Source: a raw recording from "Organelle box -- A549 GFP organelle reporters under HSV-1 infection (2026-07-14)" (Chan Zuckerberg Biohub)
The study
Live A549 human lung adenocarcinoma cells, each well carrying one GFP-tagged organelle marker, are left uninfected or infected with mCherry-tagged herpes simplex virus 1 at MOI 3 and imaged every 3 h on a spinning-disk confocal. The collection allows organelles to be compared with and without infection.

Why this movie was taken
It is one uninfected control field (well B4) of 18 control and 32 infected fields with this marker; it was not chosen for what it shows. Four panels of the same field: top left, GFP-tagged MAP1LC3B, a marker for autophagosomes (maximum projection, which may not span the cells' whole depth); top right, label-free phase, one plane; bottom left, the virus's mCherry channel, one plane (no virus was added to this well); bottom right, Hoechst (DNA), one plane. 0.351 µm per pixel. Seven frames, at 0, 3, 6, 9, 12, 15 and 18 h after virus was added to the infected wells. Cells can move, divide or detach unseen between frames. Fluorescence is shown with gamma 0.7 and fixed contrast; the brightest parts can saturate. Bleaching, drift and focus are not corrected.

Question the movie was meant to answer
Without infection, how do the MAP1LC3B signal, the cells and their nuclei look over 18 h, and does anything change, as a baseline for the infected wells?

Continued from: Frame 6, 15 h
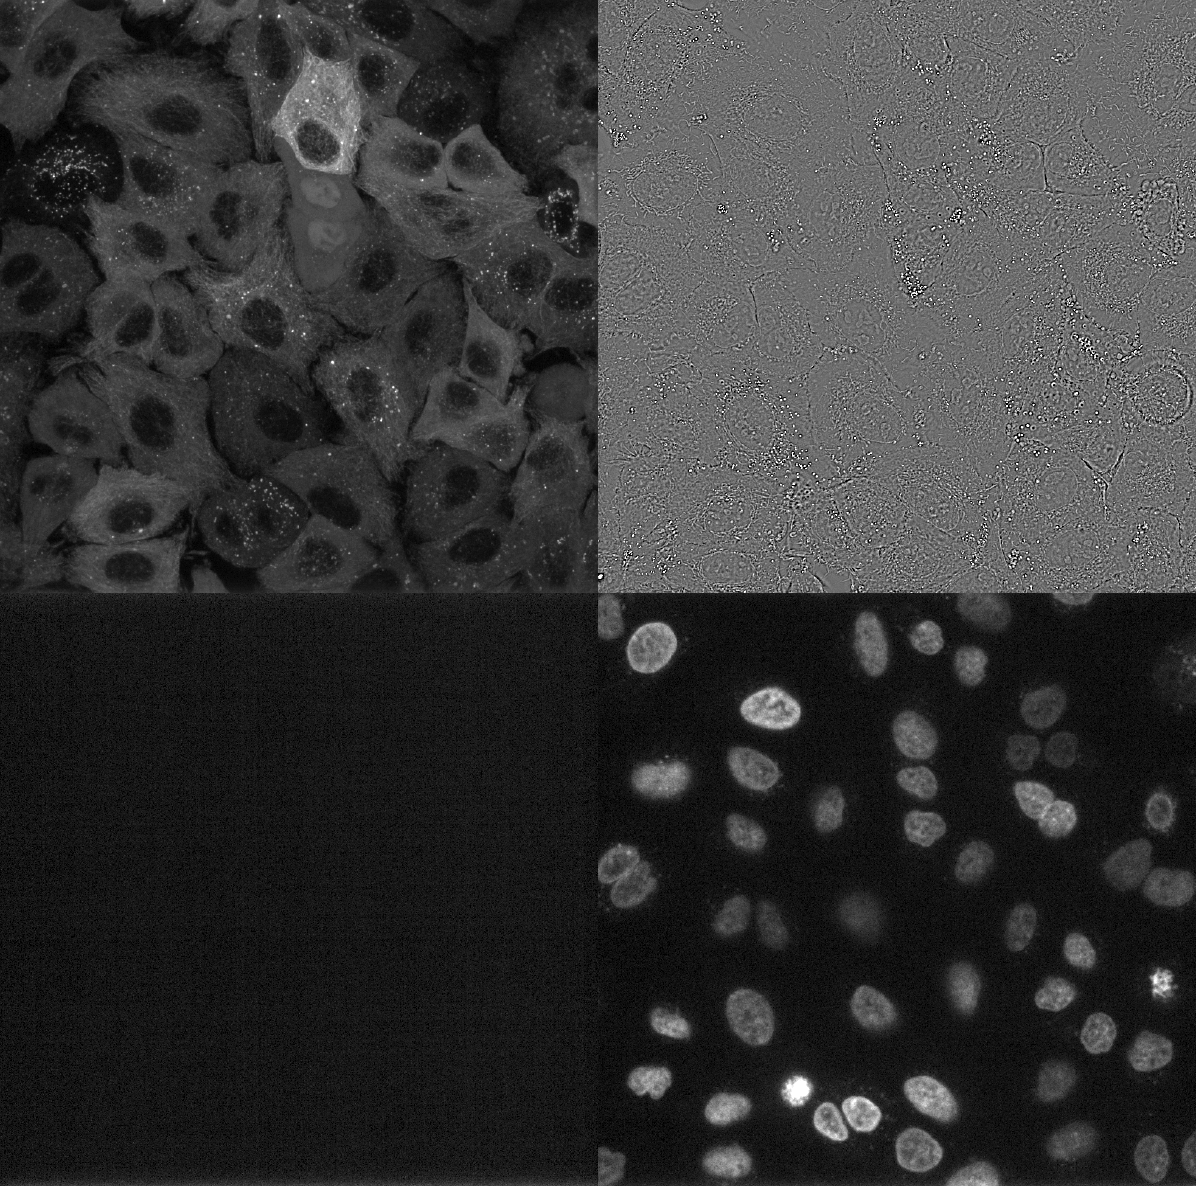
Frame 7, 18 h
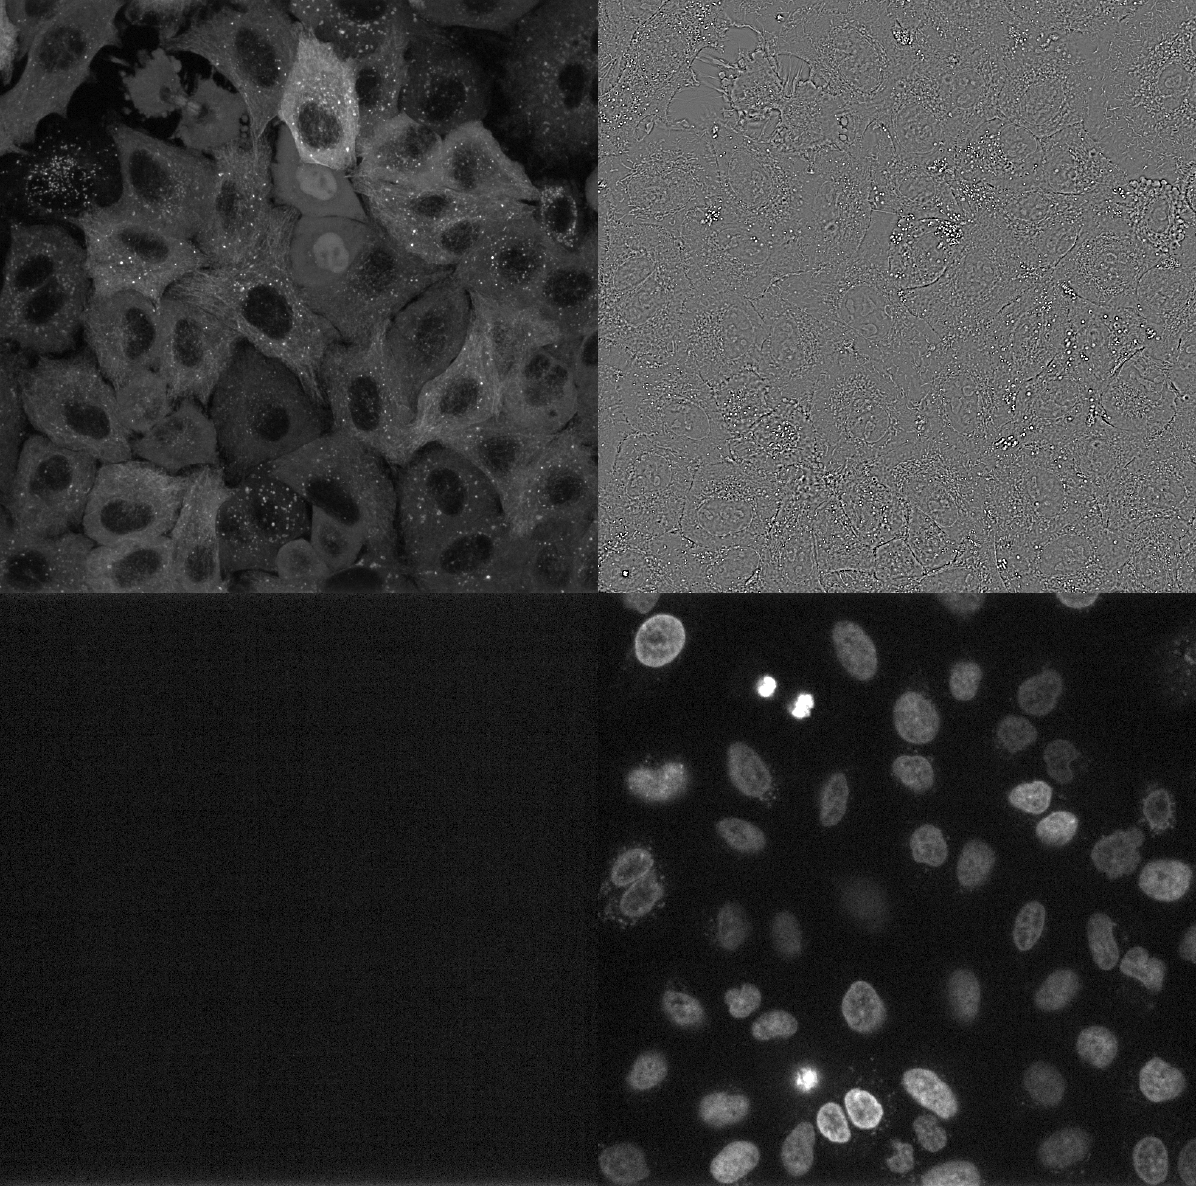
The uninfected cells are still dividing at 18 h. A cell near the top, with a large interphase nucleus at 15 h, is now in telophase: two compact, very bright chromatin masses sit in ragged-edged halves joined by a narrow bridge. LC3B brightens in parallel fibres on either side of a dark gap in that bridge, the layout of midbody microtubules, so this signal is probably microtubule-bound LC3B rather than autophagosomes. Few puncta remain in the two halves, and rounding has reopened a gap. Two large nuclei, one at lower left and one at the bottom, have each been replaced by a smaller pair, so those cells probably divided unseen. The prometaphase cell has exited mitosis; a lobed nucleus near its place may be one daughter, but segregation cannot be judged. The two nuclei of the trailing-chromatin pair have moved apart, yet still no border is visible between them, so failed abscission remains possible.

The central daughters now have a clear border between them and kept strong nuclear LC3B. Puncta have dimmed in the small right-edge cell and slightly in the left-edge cell, are unchanged in the binucleate cell, and increase in several neighbours, so autophagy remains unsynchronised. Baseline: proliferation, variable puncta, isolated death (the pyknotic remnant persists) and empty mCherry.

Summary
These uninfected A549 cells recycle cytoplasm through basal autophagy. GFP-LC3B reports membrane-bound puncta, whose number depends on both formation and clearance, and an unbound pool, part of which forms a fine mesh that is probably microtubule-bound. At 0 h the cells formed a subconfluent layer with scattered puncta and one pyknotic nucleus. They then crawled, spread and multiplied: detectable nuclei rose from about 39 to 59 and covered area from about 70% to 90%. One division was in telophase at 6 h, with re-spread daughters by 9 h. Several cells were in mitosis at 12 h, a rounded cell was in mitosis at 15 h, and a telophase pair was present at 18 h. Rounding opened gaps briefly, but the layer was nearly closed by 15 h. Rounded mitotic cells held few puncta. Puncta changed cell by cell: several cells had fewer at 6 h and some regained them at 9 h, but there was no lasting rise (about 40 per 1,000 µm² of cell at 0 and 3 h, 31 to 36 afterwards). The brightest cell dimmed by about a third as it spread, so retraction had added to its early brightness. The central cell kept LC3B in its lobed nucleus until 9 h, divided by 12 h, and both daughters regained nuclear LC3B by 15 h.

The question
The movie answers this well for one field. Without virus the cells stay attached, proliferate and fill the gaps, and two other uninfected fields, one from another well, do the same (nuclei 36 to 59 and 38 to 62). Most nuclei stay smooth and oval, but mitotic chromatin, lobed or paired nuclei and an isolated pyknotic nucleus are part of the baseline. LC3B stays mostly cytoplasmic. Its level within the covered area drifts down by about a fifth, mostly by 6 h, and the other controls also fall (by about 10 to 25%), from spreading, bleaching or lower expression. mCherry stays at background throughout. In an infected field examined for comparison, mCherry was above background from 9 h and field-median LC3B signal fell to about an eighth, far beyond control drift. Puncta alone cannot give autophagic flux, and one field sampled every 3 h cannot set a population average, so infected wells should be compared by per-cell distributions.

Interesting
First, nuclear LC3B passes to both daughters of the central cell. Nuclear enrichment of soluble EGFP-LC3 is ordinary in some lines (about 1.8-fold in COS-7, PMC2843706), so the oddity may be that its neighbours exclude LC3B from the nucleus. This lineage also lacks the fibrous mesh and has few puncta, so its reporter may bind microtubules and membranes poorly; altered acetylation or transport is also possible. The pattern is clear, its cause unknown, and one lineage cannot prove heritability. Sequencing the reporter and staining endogenous LC3B would test it.

Second, two cells with paired nuclei, at the left edge and near the bottom, remain undivided for 18 h while neighbours multiply, and may be arrested tetraploid cells. The movie may also show how such cells arise: the division with trailing chromatin at 12 h left two nuclei with no visible border between them at 15 and 18 h. I am fairly confident of the pairing, less of arrest or failed cytokinesis. A membrane marker, a FUCCI reporter and longer imaging would test this.

Third, the dim left-edge cell lost more than half its diffuse LC3B between 3 and 18 h while its puncta became brighter until 9 h and more numerous until 12 h, then dimmed. LC3B may be shifting onto membranes whose clearance is slow, but falling expression and spreading could contribute. Hoechst specks lie near its nucleus at several times; they do not match its LC3B puncta, which argues against bleed-through, although the optical planes differ, and similar specks surround other nuclei, so they do not identify a lysosomal block. Confidence is low; a lysosome marker, tandem mCherry-GFP-LC3 and bafilomycin would separate these.

